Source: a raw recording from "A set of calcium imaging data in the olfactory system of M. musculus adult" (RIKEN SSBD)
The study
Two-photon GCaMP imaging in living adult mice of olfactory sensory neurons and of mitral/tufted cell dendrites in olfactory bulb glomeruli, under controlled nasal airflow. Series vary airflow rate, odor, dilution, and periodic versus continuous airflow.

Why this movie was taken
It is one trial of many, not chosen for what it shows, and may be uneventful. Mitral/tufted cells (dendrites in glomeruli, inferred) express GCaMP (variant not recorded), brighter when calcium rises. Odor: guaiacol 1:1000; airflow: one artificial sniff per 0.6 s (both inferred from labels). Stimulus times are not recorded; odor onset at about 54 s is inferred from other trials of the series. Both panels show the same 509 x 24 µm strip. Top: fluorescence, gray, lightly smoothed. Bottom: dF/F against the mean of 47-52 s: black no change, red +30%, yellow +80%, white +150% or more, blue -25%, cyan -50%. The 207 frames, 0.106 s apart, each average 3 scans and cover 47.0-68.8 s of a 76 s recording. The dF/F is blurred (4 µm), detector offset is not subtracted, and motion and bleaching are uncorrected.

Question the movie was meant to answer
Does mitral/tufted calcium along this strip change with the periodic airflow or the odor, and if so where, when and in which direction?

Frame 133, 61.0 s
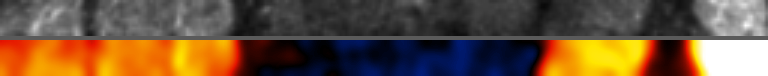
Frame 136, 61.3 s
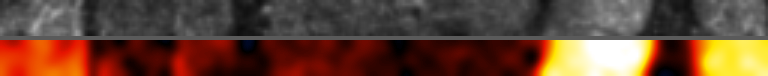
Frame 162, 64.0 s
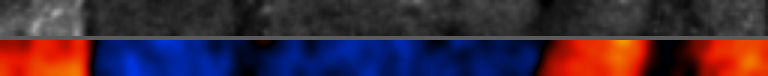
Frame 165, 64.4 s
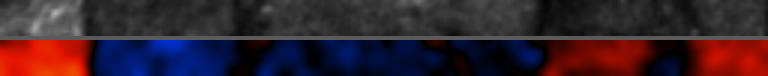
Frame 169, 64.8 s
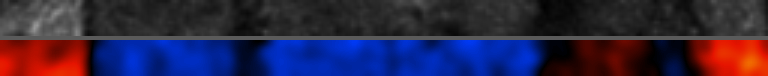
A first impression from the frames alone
A strong responder stops abruptly, drops below its pre-odor mean and loses most of its airflow rhythm. Seen: after about ten full bursts near 150%, the last at 60.7 s, the third glomerulus misses the 61.3 s burst. It is below its mean by 61.7 s and stays roughly 10-15% low to 68.8 s, with only a few percent of sniff-timed swing. The central glomeruli keep cycling, and the outermost tufts across one gap stay raised. Before odor this channel followed the airflow early in each cycle, so both its level and its airflow response are reduced. Inference: receptor-level adaptation of its sensory neurons, GABA-B or dopamine presynaptic inhibition, or mitral/tufted afterhyperpolarization. Loss of the mechanical airflow response as well would suggest a shared sensory-neuron site of adaptation. Bleaching or slight axial drift could explain the level, but less easily the sudden stop.

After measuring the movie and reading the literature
Glomerulus goes quiet after the odor ends
In one trial, a glomerulus that responded strongly to an odor fell below its starting level when the odor apparently ended and, for the remaining 7 s, showed only about a third of its earlier response to each puff of air, although other glomeruli weakened too and only one clearly kept its rhythm.

The tests that would settle this could not be run: there is no blank trial, repeat, stimulus record, recovery period or sensory-axon movie. What follows concerns one glomerulus in one trial.

The observation holds. The glomerulus between the first two dark gaps follows each artificial sniff before odor, fires ten large bursts between 55.3 and 60.6 s, then decays with a 0.28 s time constant. "Stops abruptly" is best read as the odor ending near 61 s. Two of the three large responders miss the next predicted burst, and the right central glomerulus is released from depression. The third, R1, makes one more smaller rise near schedule before decaying slowly, and R2 makes a delayed wave, which count against a clean offset but could reflect lingering odor. I put offset at about 88%.

The aftermath is robust in the pixels. All ten later sniff cycles lie below every pre-odor cycle in swing, mean and minimum, and all eight sub-columns agree. The level is about 24% low after undoing the gamma, or about 12% in the file's dF/F units. The swing is 29% of its earlier size, or 33% in the dF/F panel, so gamma and baseline choice did not produce it. A small rhythm remains and may be recovering. Position is stable late on and the right gap barely dims. A simple supralinear-indicator model predicts much less loss, 0.70 or more.

Selectivity is weaker than the reader implied. The left central glomerulus keeps 82%, showing that airflow still worked, but four of five rhythmic regions lose half or more. In the left tuft and right central glomerulus the loss began during odor, and the right central one was not net excited. Only two of four sustained responders finish below baseline. The right central glomerulus ends 34% low, so slow drift or a wider inhibitory effect may contribute.

Post-odor suppression of excited mouse glomeruli is already published (PMC13066794, opened). What is left as new is only the reduced response to clean airflow in that period. I found no report of it, but the last searches were refused and the probable source, Iwata et al. 2017, was not read.

Level and rhythm loss are seen; cause is not. Sensory adaptation, presynaptic inhibition, lateral inhibition and afterhyperpolarization remain open. The useful next test is clean-air responses before and after odor in sensory axons and mitral/tufted dendrites of the same glomerulus, with blanks and repeats.

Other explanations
1. Sudden failure or adaptation with odor still on: about 7%. For: R1 continues briefly. Against: target and R2 miss the same sniff and right central is released.

2. Bleaching or axial drift as main cause: about 5%. Against: stable structure late, gap nearly unchanged, loss of 70% of swing. For: right central declines to -34%, so a minor contribution is not excluded.

3. Weaker airflow: about 10%. For: 4 of 5 rhythmic regions weaken. Against: left central 0.82.

4. Bulb-wide or lateral inhibition: about 30%. For: right central loses more than half without net excitation, from odor onset on. Against: left central is spared.

5. Supralinear indicator with a lower resting level: at most about 5% as sole cause. A power-law toy model (exponent up to 3, offsets up to 8 units) predicts a swing ratio of 0.70-1.00 from the trough fall alone; 0.29 was seen. This replaces my earlier 15%; the real indicator is unknown.

6. Mitral/tufted afterhyperpolarization or GABA-B/dopamine presynaptic inhibition: about 30% together; no test here separates them from sensory adaptation. Mechanisms 4 and 6 and sensory adaptation may coexist.

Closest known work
Nearest is PMC13066794 (opened): two-photon GCaMP6f of mouse mitral/tufted glomerular dendrites, 5 s odor. SAME: suppression of odor-excited glomeruli after odor ends. DIFFERS: population analysis at 5 um/pixel; in the passages read, no test of controlled airflow-locked responses during the suppression. LEFT AS NEW: only the reduced clean-airflow swing in the post-odor period, in one glomerulus of one trial.

PMC4585128 (opened): glomerular odor responses about 70% of baseline 1 min after a 30 s odor, with reduced peripheral input. DIFFERS: tests odor pulses, longer odor.

PMC8059884 (opened): suppressive mitral/tufted signals often co-occur with reduced glutamate, possibly from sensory adaptation or receptor inhibition. DIFFERS: not a post-odor airflow test.

PMC7378796 and PMC13116878 (opened): airflow or sniff locking; no post-odor change found in passages read.

PMC3578271 (opened): OFF and inhibited juxtaglomerular cells; different cells.

PMC6597857 (opened): residual odor can cause small transients after odor, relevant to R1 and R2.

PMC4463813 (not opened, abstract): mitral afterhyperpolarization, a candidate mechanism only.

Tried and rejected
Saturation and repeated frames: not the cause. Registration: first script failed on an unsupported argument, rerun in a check. Gamma choice: ratio 0.29 or 0.31, and 0.33 in the dF/F panel, so not a display effect. Averaging of 3 scans gives 0.106 s sampling, about 5.7 samples per 0.6 s sniff, used identically before and after. The dF/F baseline (47-52 s) cannot create the loss because the gray panel shows it. Excerpting ends at 68.8 s, so duration and recovery are open. Complete loss of rhythm: not claimed. Selective loss in strong responders: rejected. Indicator nonlinearity alone: too small in a toy model. Phase of the residual: not interpreted. Neighboring trial: unavailable. Two searches, on mechanosensation and cross-adaptation, could not be run.

